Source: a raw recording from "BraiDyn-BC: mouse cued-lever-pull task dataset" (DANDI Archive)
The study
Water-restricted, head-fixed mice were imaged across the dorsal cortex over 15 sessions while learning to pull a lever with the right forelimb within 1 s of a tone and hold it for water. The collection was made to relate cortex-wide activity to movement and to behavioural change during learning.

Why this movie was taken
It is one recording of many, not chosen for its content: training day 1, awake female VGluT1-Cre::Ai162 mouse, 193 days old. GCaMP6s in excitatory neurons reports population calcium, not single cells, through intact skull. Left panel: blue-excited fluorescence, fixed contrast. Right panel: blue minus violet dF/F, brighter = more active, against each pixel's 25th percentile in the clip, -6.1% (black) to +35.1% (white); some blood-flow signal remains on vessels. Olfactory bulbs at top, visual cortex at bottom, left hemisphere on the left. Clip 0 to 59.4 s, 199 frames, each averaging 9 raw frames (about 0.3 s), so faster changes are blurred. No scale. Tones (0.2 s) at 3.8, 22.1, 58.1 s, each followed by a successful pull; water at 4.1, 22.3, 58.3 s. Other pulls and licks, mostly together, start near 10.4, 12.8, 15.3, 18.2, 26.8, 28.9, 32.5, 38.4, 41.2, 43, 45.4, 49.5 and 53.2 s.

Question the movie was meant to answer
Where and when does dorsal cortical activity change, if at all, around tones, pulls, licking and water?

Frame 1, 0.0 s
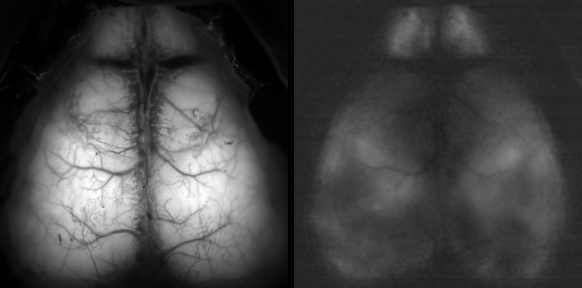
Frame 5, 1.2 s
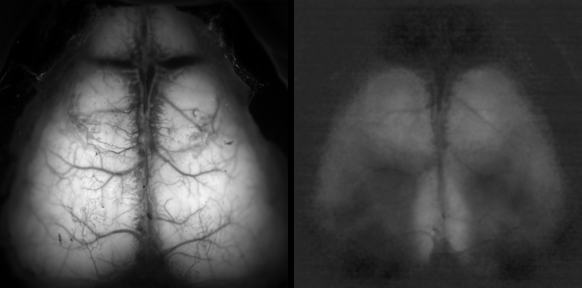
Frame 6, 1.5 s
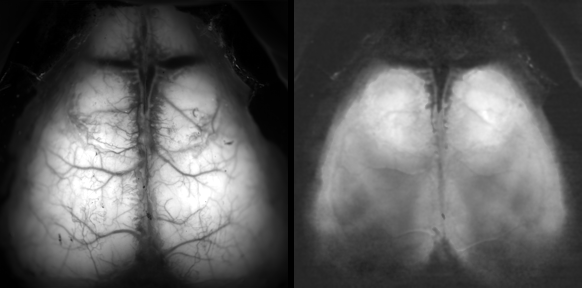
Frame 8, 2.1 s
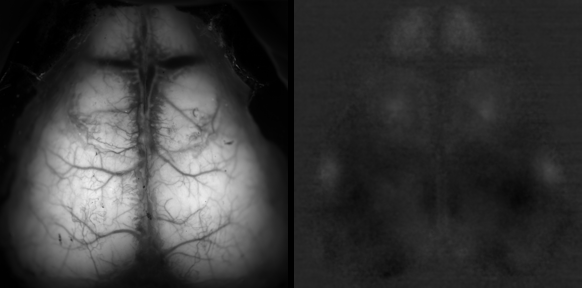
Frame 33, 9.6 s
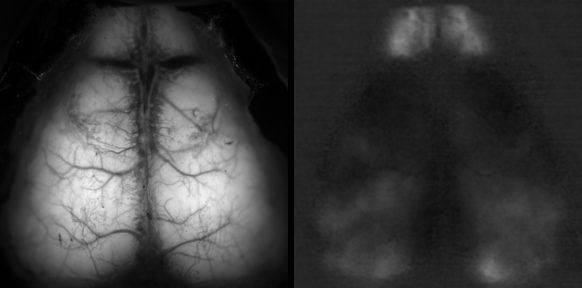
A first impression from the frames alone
Olfactory bulbs fall during the medial cortical pattern and rise after the limb/trunk pattern. Seen: the bulbs are below baseline at 1.2, 15.0, 21.3, 37.2, 49.2, 52.5 and 56.7 s, when medial or frontal cortex leads. They are bright at 6.6-9.9, 23.7, 33.9, 54.3 and 59.4 s, during or after limb/trunk or broad movement-related activity. The summary gives a 0.3-0.6 s lag behind limb cortex, and at 36.6 and 47.7 s the bulb fall came first. Known: sniffing modulates bulb activity, and breathing changes with movement and arousal. Inference: a respiratory or neuromodulatory state may organise both cortex and bulb, and could lead the cortical switch. Slower bulb calcium decay could explain the lag but not falls that come first.

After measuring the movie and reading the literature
Olfactory bulbs lag movement activity, low before bouts
In six of six one-minute recordings from four head-fixed mice, calcium activity in the olfactory bulbs followed limb and trunk cortex by about 0.3-0.6 s and tracked body movement; it was usually low just before medial cortex lit up, but a bulb fall did not forecast medial activity better than chance, so a bulb-led cortical switch is not supported.

Tests that came out against parts of my reading, or could not be run, come first. With limb cortex as the only predictor, medial activity adds a negative bulb term in this movie and in another from the same mouse. Medial rises follow bulb falls more often than chance in three of six movies, from two mice. My test of medial activity beyond limb and bouts is null in six of six, but injected suppression shows it blind in two of them. Breathing, pupil and full-rate timing were not available.

What is seen: the two bulbs brighten and darken together (r=0.98), strongly, in raw blue light too, with little violet change in this movie. At most listed times they are low while medial or frontal cortex is raised.

The boldest claim kept is that the bulbs follow limb/trunk cortex by 0.3-0.6 s (r=0.68-0.78) and track body movement (r=0.64-0.82) in six of six clips from four mice. Around bouts in this movie, medial cortex peaks at 0.3 s, limb at 0.6-0.9 s and bulbs at 1.5 s, from a trough at onset (14 bouts). Thirteen of 15 medial rises lie within 0.6 s of a bout, and 11 of the 12 bulb falls that came before one were seen 1.8-3.3 s after the last bout. So a new medial rise usually finds the bulbs near their floor.

Does the bulb lead the switch? Falls came before 12 of 15 medial rises. Yet of 19 bulb falls only 32% were followed by a medial rise within 1.5 s, against 41% by chance, and no movie of six exceeded chance. The bulb does not move at the rise itself (-0.04%), and its history helps predict medial activity in one of six movies only, from another mouse where both rise together. Low bulb activity is common before medial rises (five of six movies) but does not announce them.

Some dips, at 36.6, 37.2, 49.2 and 56.7 s, exceed what limb activity predicts. In other3 many bulb falls precede medial rises away from bouts, and in other6 the bulb fell before medial dominance while limb did not. A quiet or suppressed bulb state before some medial events therefore remains possible.

Averaging to 0.3 s cannot create lags between regions of one frame, but hides finer order; a 25th-percentile baseline makes mildly negative values ordinary.

The source paper already says, for one session, that bulb traces match pupil dilation around lever pulls. Links from movement to breathing and from sniffing to bulb calcium make sniffing plausible; here it is inference. New here are only the lag and the pre-rise trough, both descriptive.

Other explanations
1. Respiratory or neuromodulatory state leading the cortical switch (reader): for, bulb falls precede medial rises above chance in 3 of 6 movies. Against, bulb falls do not forecast medial rises in 6 of 6, and bulb history does not help predict medial activity in 5 of 6. About 7%. A quiet state that is common before medial rises but does not trigger them stays compatible.
2. Active bulb suppression around medial events: for, limb-only negative term in one mouse and residual dips at four times. Against, bulb step at the rise -0.04% main, -0.33 other6, +1.04 other4; no term beyond limb plus bouts where the test has power (main, other4). About 13%; not excluded, especially in other6.
3. Haemodynamic or motion artefact: in main, violet residual small and unrelated. About 5%. Not testable this way in other3 and other5 because pixel damping makes the residual copy the signal (r=0.97).
4. Light bleed from frontal cortex: rejected, bulb dark while frontal cortex is 25-30%.
5. Indicator decay: probably contributes to lag and slow falls; input timing cannot be separated without deconvolution.

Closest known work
Nearest: PMC12307678 (opened), same dataset; OB follows pupil around lever pulls in one session. Left as new: the 0.3-0.6 s bulb lag behind limb/trunk cortex in 6 of 6 clips and the low bulb level before medial rises in 5 of 6; both modest and descriptive.
PMC6893036 (opened in passages): breathing rate rises with locomotion and oxygen rises in frontal cortex and bulb; oxygen, not bulb calcium.
PMC3610170 (opened in passages): awake mitral/tufted GCaMP signal predicted by sniff timing; odour trials, no cortex.
PMC7378796 (opened in passages): bulb sniff-locking changes with brain state; no movement task.
PMC8007577, PMC8046996, PMC5906445 (not opened, listed): respiratory rhythms from the bulb reach forebrain; fast rhythms, not second-scale calcium.

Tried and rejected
Noise, blood flow and light bleed: checks. Residual bulb-medial cross-correlation after limb: p=0.51 main, 0.59 other4, below 1/165 other6, 0.55-0.71 in the other mice. Medial with limb only (wider lags): negative in main and other6, p=0.30-0.63 elsewhere; with bouts only, medial adds information in main (0.017), other4 and other5, with positive summed coefficients. Bulb history to medial: p=0.18, 0.89, 0.23, 0.30, 0.70, and 0.011 in other2. Falls to rises: p=0.89, 0.30, 0.94, 1.0, 0.80, 0.79 (a rise during a fall is not counted). Processing: 0.3 s averaging blurs order within a frame and can flatten lags, but all regions share frames, so it cannot create a lag between them. Baseline is each pixel's 25th percentile, so values just below zero are expected about a quarter of the time; 'below baseline' alone is not suppression. Each clip is 1 of 30 minutes. ROIs were hand-scaled. Dozens of tests, no multiplicity correction.

